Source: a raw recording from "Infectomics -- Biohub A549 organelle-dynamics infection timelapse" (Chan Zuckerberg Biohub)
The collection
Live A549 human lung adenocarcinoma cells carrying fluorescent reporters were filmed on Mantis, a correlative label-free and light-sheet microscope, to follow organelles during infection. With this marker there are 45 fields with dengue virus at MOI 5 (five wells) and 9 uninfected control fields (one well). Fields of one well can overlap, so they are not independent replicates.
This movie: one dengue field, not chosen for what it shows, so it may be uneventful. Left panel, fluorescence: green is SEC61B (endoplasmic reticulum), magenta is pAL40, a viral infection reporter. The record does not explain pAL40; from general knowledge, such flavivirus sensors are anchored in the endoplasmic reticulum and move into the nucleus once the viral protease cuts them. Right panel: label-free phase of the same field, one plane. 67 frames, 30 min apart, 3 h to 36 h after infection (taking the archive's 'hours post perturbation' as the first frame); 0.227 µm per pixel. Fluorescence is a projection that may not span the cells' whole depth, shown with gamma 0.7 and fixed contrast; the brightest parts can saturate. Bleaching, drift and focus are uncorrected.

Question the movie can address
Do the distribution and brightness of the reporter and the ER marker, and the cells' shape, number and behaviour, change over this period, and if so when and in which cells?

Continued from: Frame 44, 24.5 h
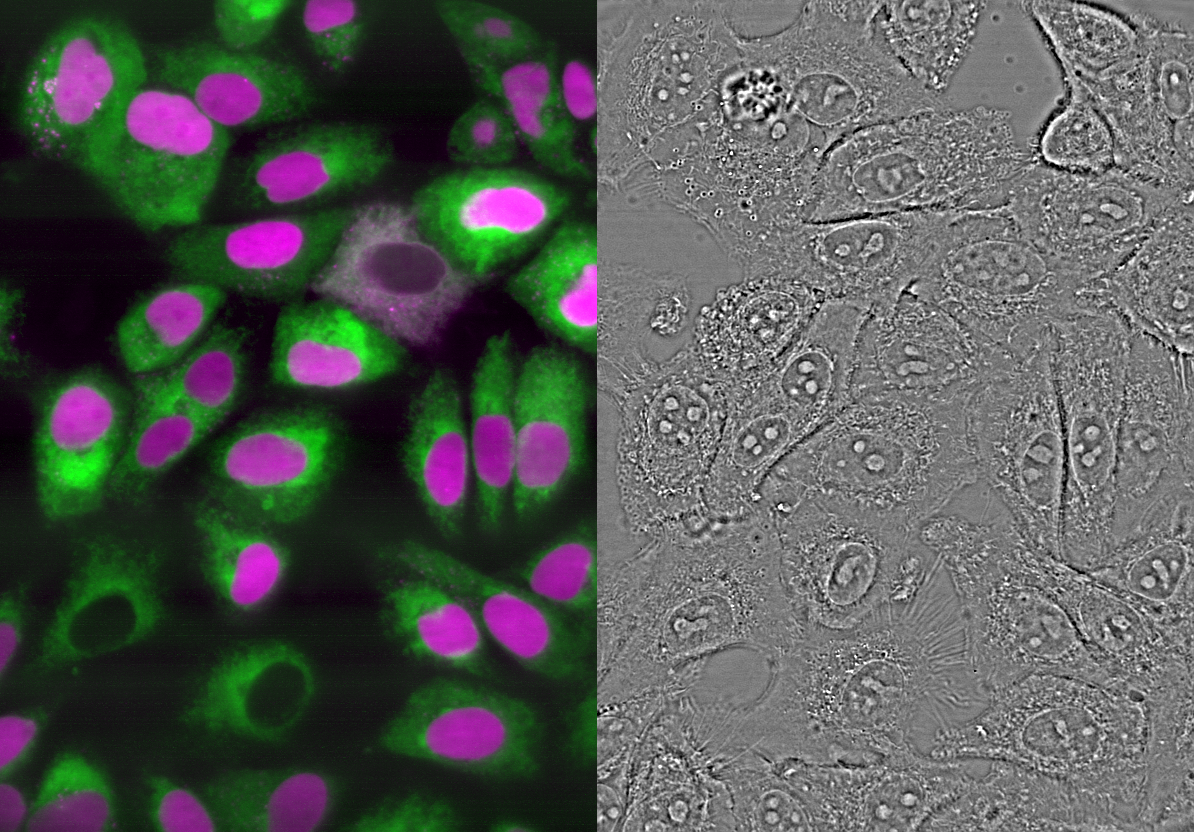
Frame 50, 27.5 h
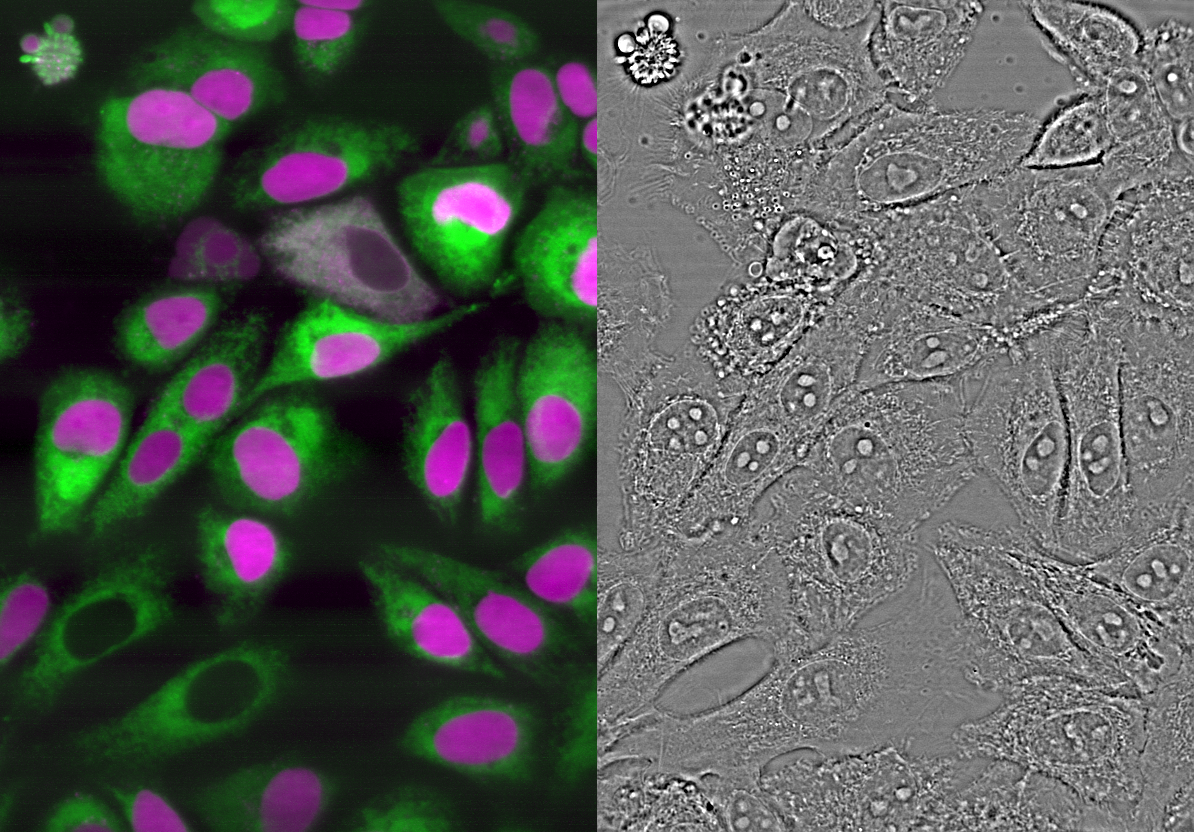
Two cells with pAL40-filled nuclei now die, the first deaths here traceable to reporter-positive cells. The punctate upper-left cell is intact at 25.5 h, but by 26.0 h its nucleus is gone and it has broken into blebs; by 26.5 h a compact, displaced cluster carries both markers, as expected of apoptosis. The cell left of the elongated central cell follows. At 26.5 h its shrunken nucleus is lobed and SEC61B is nearly lost; by 27.5 h dim pAL40 fills a swollen, blebbed body, suggesting failure of the nuclear barrier and perhaps secondary lysis. Neither re-forms daughters, unlike the earlier blebbing mitoses.

Death well after reporter activation fits virus-induced killing, but most filled-nucleus cells survive, so cleavage alone does not predict imminent death. In a lower-right filled-nucleus cell, small clear vacuoles appear around the nucleus by 27.5 h, a new sign of stress. The central cell extends toward the dying neighbour with its nucleus still dim. Some notches smooth while the bright upper-right nucleus indents again, so nuclear deformation remains dynamic. I see no clear mitosis.

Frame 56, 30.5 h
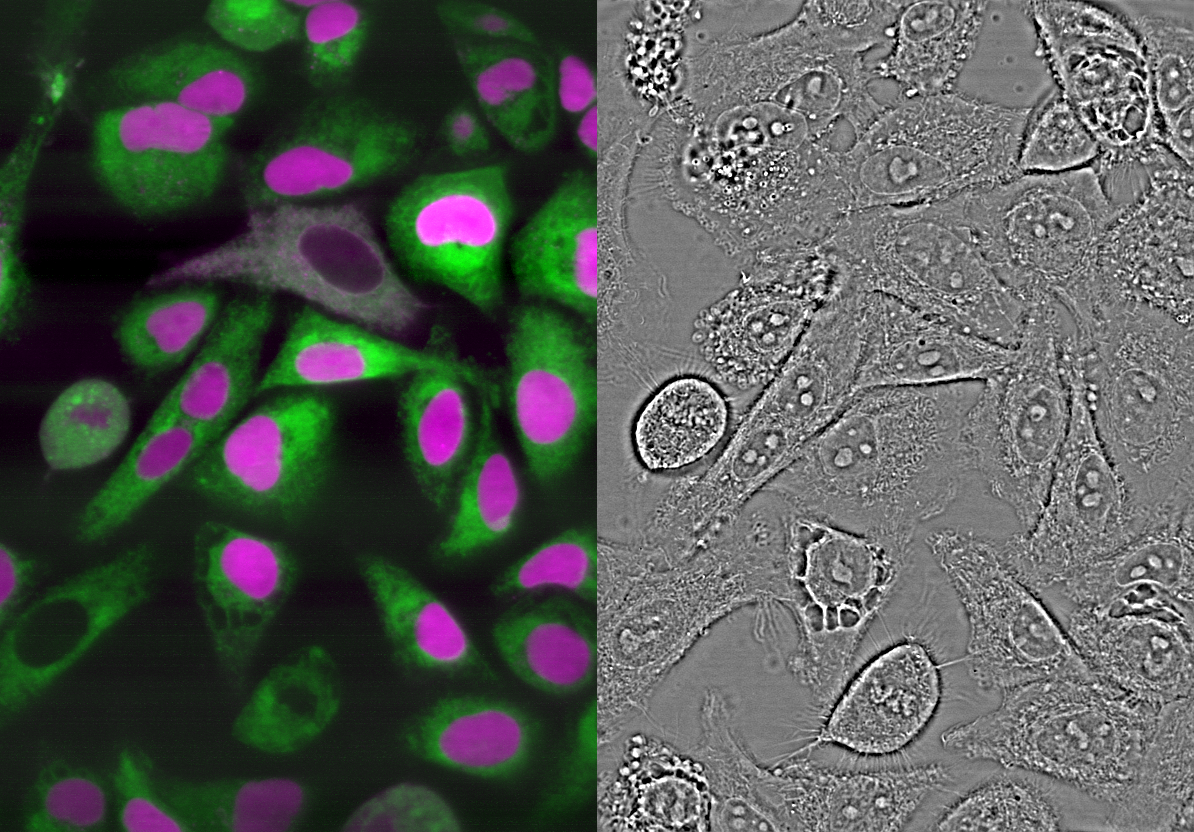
Several infected cells now develop large clear vacuoles, extending the stress response that began in the lower-right cell. There the small vacuoles merge into a few large ones by 29.5 h and have nearly gone by 30.5 h, so the response can be brief. Two upper-right cells vacuolate at 28.5 h, the smaller one clearing by 30.0 h. A bottom-left cell and the lower-central filled-nucleus cell follow by 29.0 h, the latter with SEC61B confined to strands between dark lumens. I see no such vacuolation in uninfected cells of this age. Zika can cause paraptosis-like vacuolation from ER (PMC6971992), but swollen endosomes or macropinosomes would look similar.

Division resumes, so the slowing suggested at 24.5 h was not a lasting arrest. The left cell with one-sided ER rounds at 30.0 h, disperses its nuclear pAL40 and keeps a bar-like central zone, probably a metaphase plate. A pAL40-poor cell and one at the bottom edge also round, probably for mitosis; daughters are needed.

The dying cell loses its remaining pAL40 by 28.0 h, supporting lysis. The elongated central cell extends into that space without visible cleavage. The bright upper-right nucleus stays indented against dense ER throughout, strengthening the case for sustained remodelling there.

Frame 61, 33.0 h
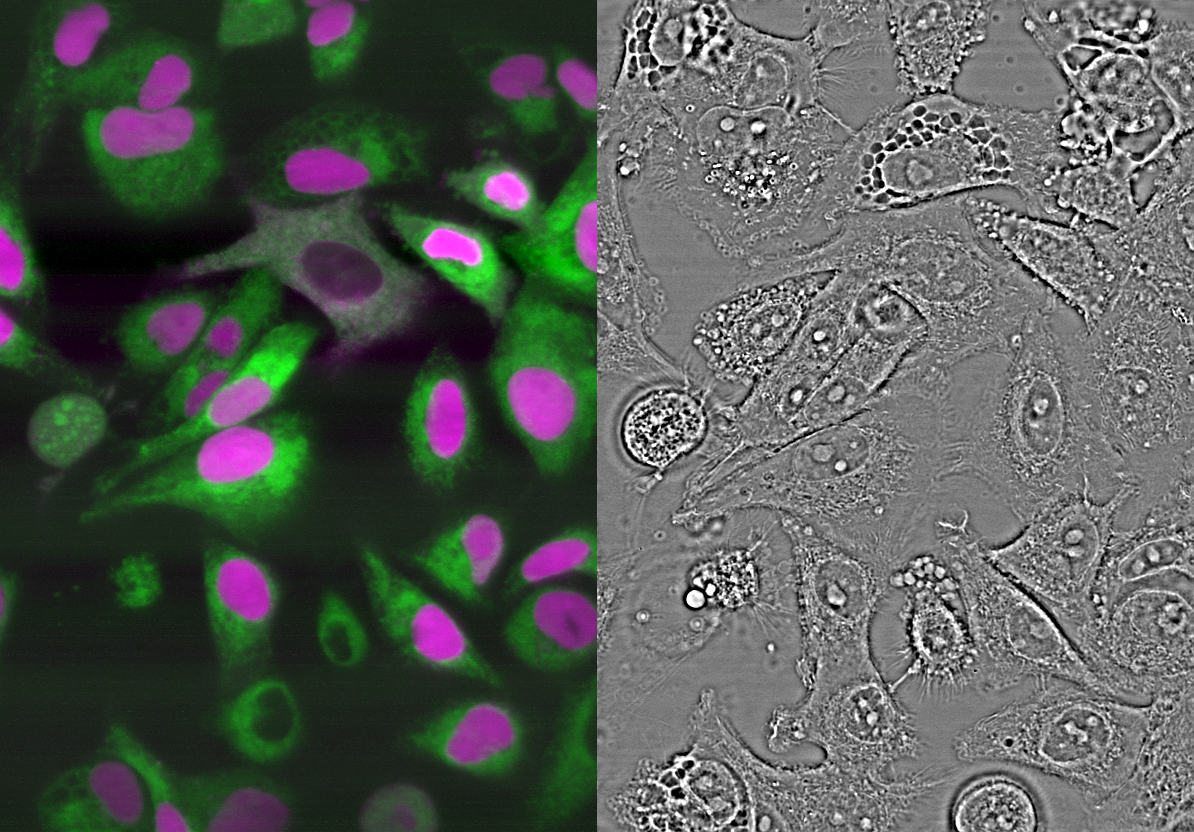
Infected cells now take divergent paths: some finish mitosis, others linger in it, and several die. The bright upper-right cell disperses its nuclear pAL40 at 32.0 h, and by 33.0 h two daughters have reconcentrated it, so even its strongly indented nucleus could complete division. The rounded pAL40-poor cell also divides, separating by 32.0 h.

By contrast, the left and bottom-edge cells stay rounded for 2.5 to 3 h without daughters, whereas uninfected cells here divide within about an hour of rounding. In the left one the pAL40 bar fades and SEC61B gathers into bright foci, so prolonged mitosis or slow death both remain possible.

Three cells are probably lost. A pAL40-poor cell, spread at 30.5 h, contracts by 31.0 h and is a ragged remnant by 33.0 h. Two upper-right neighbours with modest nuclear pAL40 follow: the spindle-shaped one rounds at 32.0 h and leaves blebbing debris, and the small one, free of vacuoles since 30.0 h, is intact at 32.5 h but fragmented at 33.0 h. Losing its vacuoles did not ensure its survival.

Vacuoles progressively ring the nucleus of the cell above the elongated central cell, leaving SEC61B as a mesh between lumens. The lower-central cell loses most of its vacuoles by 31.5 h. The central cell's nucleus stays dim.

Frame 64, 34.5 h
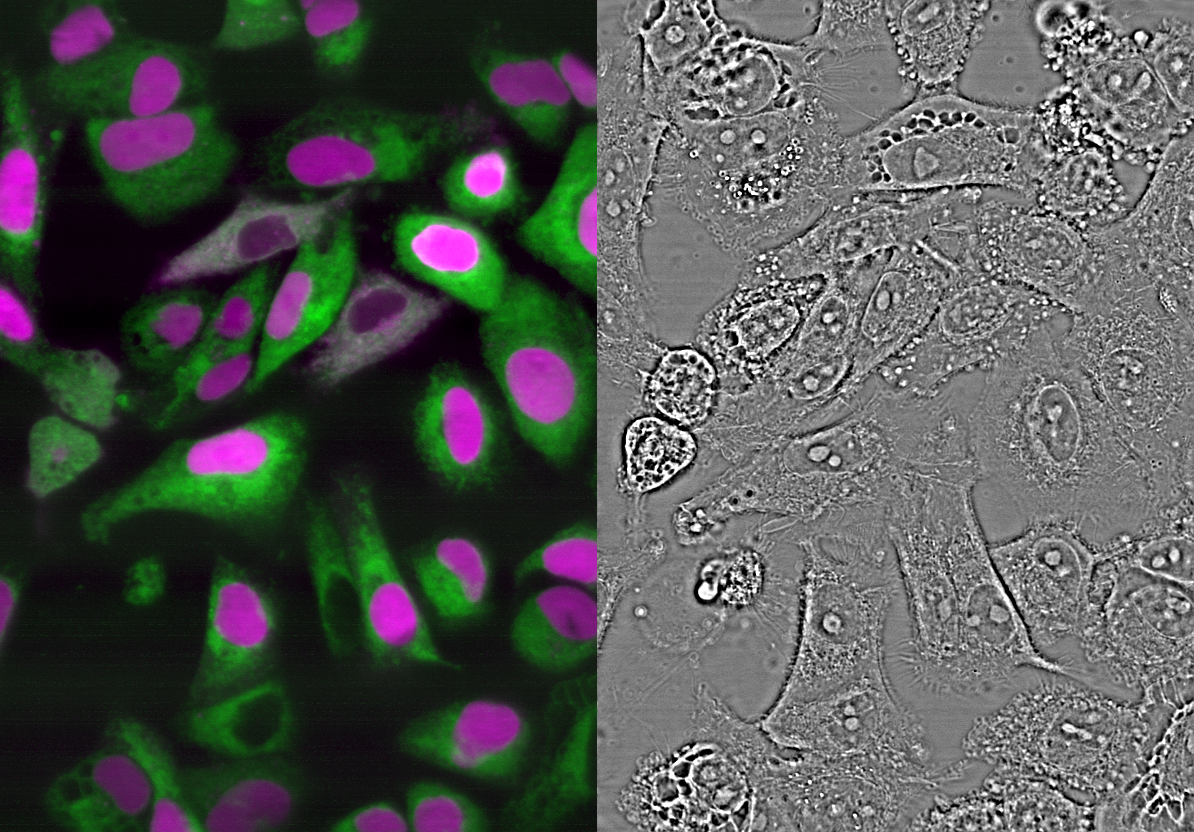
The elongated central cell, long without visible cleavage, now divides and gives the movie's best internal control. At 33.5 h it contracts around an irregular clearing, probably condensed chromosomes; by 34.0 h there are two daughters, and by 34.5 h both have spread. Their reforming nuclei still exclude most pAL40, which stays overlapping SEC61B. Opening the nucleus in mitosis is therefore not enough to fill it, as expected if uncleaved reporter is anchored in the ER. This lineage is probably uninfected or not yet making active protease.

The bottom-edge cell ends a mitosis of about three hours: it blebs at 33.5 h and has two daughters with filled nuclei by 34.5 h. The left rounded cell blebs violently at 34.0 h and becomes two bodies by 34.5 h, but neither has a clear filled nucleus. Delayed, abnormal division or apoptotic fragmentation both remain possible.

Above the central pair, perinuclear vacuoles shrink and thin out, and the large upper-right cell loses its merged vacuoles by 34.0 h, so vacuolation can reverse. The bottom-left cell stays heavily vacuolated. The two dead upper-right neighbours remain as granular debris with little of either marker.

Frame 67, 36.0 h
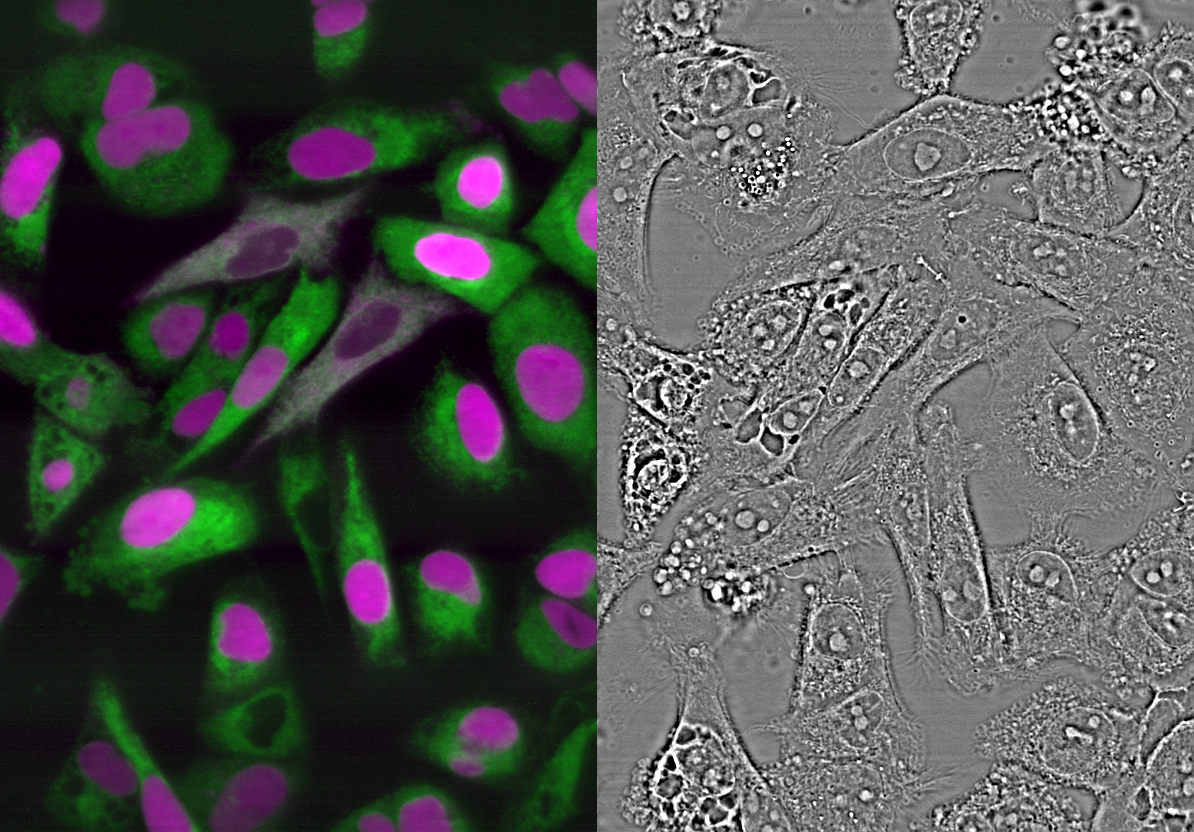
The left cell completes its slow division: by 35.0 h its lower daughter has a small pAL40-filled nucleus, and by 36.0 h both have flattened with nuclear signal. This argues against the fragmentation left open at 34.5 h. Mitosis took over four hours, against about an hour in uninfected cells, and the daughters have unusually small nuclei and vacuole-like gaps in SEC61B. Viral stress or faulty chromosome segregation could explain this, but neither is shown.

The elongated central cell's daughters spread further and still keep pAL40 on their ER, even as one nucleus becomes lobed. Nuclear deformation therefore does not require visible protease activity.

Vacuoles disappear from the cell above them by 35.0 h, yet new ones form in the clustered cells to their left, and the bottom-left cell is still heavily vacuolated seven hours after it began. The response is asynchronous and reversible only in some cells. The lower-central filled-nucleus cell migrates against the dead remnant; engulfment is possible.

The film ends with protease reporting in most reporter-expressing cells, scattered deaths and no general ER collapse. Uninfected fields show no pAL40-filled nuclei and no comparable vacuolation, so both are probably effects of infection; slow mitosis rests on only a few cells.

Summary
Dengue translates its polyprotein at the ER, where NS2B-NS3 helps cut it. A similar sensor is freed from the ER by this protease and enters nuclei from about 8 h after infection (PMC9640912). Here pAL40 was cytoplasmic at 3 h. In one undivided cell nuclear pAL40 doubled from 6.5 to 8.0 h; many cells followed by 12 h and most reporter-expressing cells by 17 h, asynchronously. One late cell rose from a nucleus-to-cytoplasm ratio below one at 15 h to above eight at 27.5 h. No nucleus filled in two uninfected fields, and a second dengue well followed the same course. Mitosis dispersed nuclear pAL40, and daughters usually reconcentrated it within an hour. In one lineage pAL40 stayed on the ER, even after division at 34.0 h.

SEC61B became one-sided beside the nucleus in about half or more of reporter-positive cells after 12.5 h, against at most about one in ten uninfected cells. Cells kept migrating and dividing, but two late mitoses lasted about three and over four hours. Two reporter-positive cells died from 26.0 to 27.5 h; two more, modestly labelled, and a pAL40-poor cell were probably lost by 33.0 h. Vacuoles appeared from 27.5 h. Infection was never confirmed independently of the reporter.

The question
Largely yes. Reporter distribution changes clearly: cytoplasmic at 3.0 h, nuclear in many cells at 12.0 h and most at 17.0 to 36.0 h, with the elongated central lineage as an exception. Saturation and bleaching prevent a reliable total. SEC61B redistributes, its brightest perinuclear sector holding near control levels while the rest thins; its overall brightness falls by roughly 40% in dengue and uninfected fields alike, so that fall is not viral. Cell number rises early through division, though migration across the field edges blurs counts. Vacuolation and filled nuclei were not seen in uninfected fields and recur in the second dengue well, so both are probably infection effects. Nuclear notching is not specific, as uninfected nuclei also become lobed. Slow mitosis is suggestive: uninfected divisions took about an hour, but few cells are involved. The uninfected fields share one well, and pAL40-poor cells cannot report.

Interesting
1. The elongated central lineage keeps its nuclei dim through 36 h, including after mitosis. It may have escaped infection, restricted replication or carry an uncleavable reporter. I am confident of the pattern, not the cause. Stain for dsRNA and NS3, and sequence the reporter.

2. Large vacuoles form from 27.5 h, merge, and disappear within hours in several cells, while one bottom-left cell stays vacuolated from 29.0 to 36.0 h and one cell dies three hours after clearing them. They could be swollen ER, as in Zika infection (PMC6971992), endosomes or macropinosomes. The timing and reversibility are well supported, identity is not. Use luminal ER and endosomal markers, dextran uptake and electron microscopy.

3. Cytoplasmic pAL40 puncta fall by more than 90% per cell area in this field and in the second dengue well, but only by a little over half in two uninfected fields. Bleaching, dilution and turnover can explain the shared part; the excess is probably linked to infection, perhaps because cleavage removes reporter that would otherwise feed the puncta. The central cell also loses puncta without visible cleavage, so cleavage cannot be the whole cause. Test with a lysosomal marker and a protease inhibitor or cleavage-dead sensor.

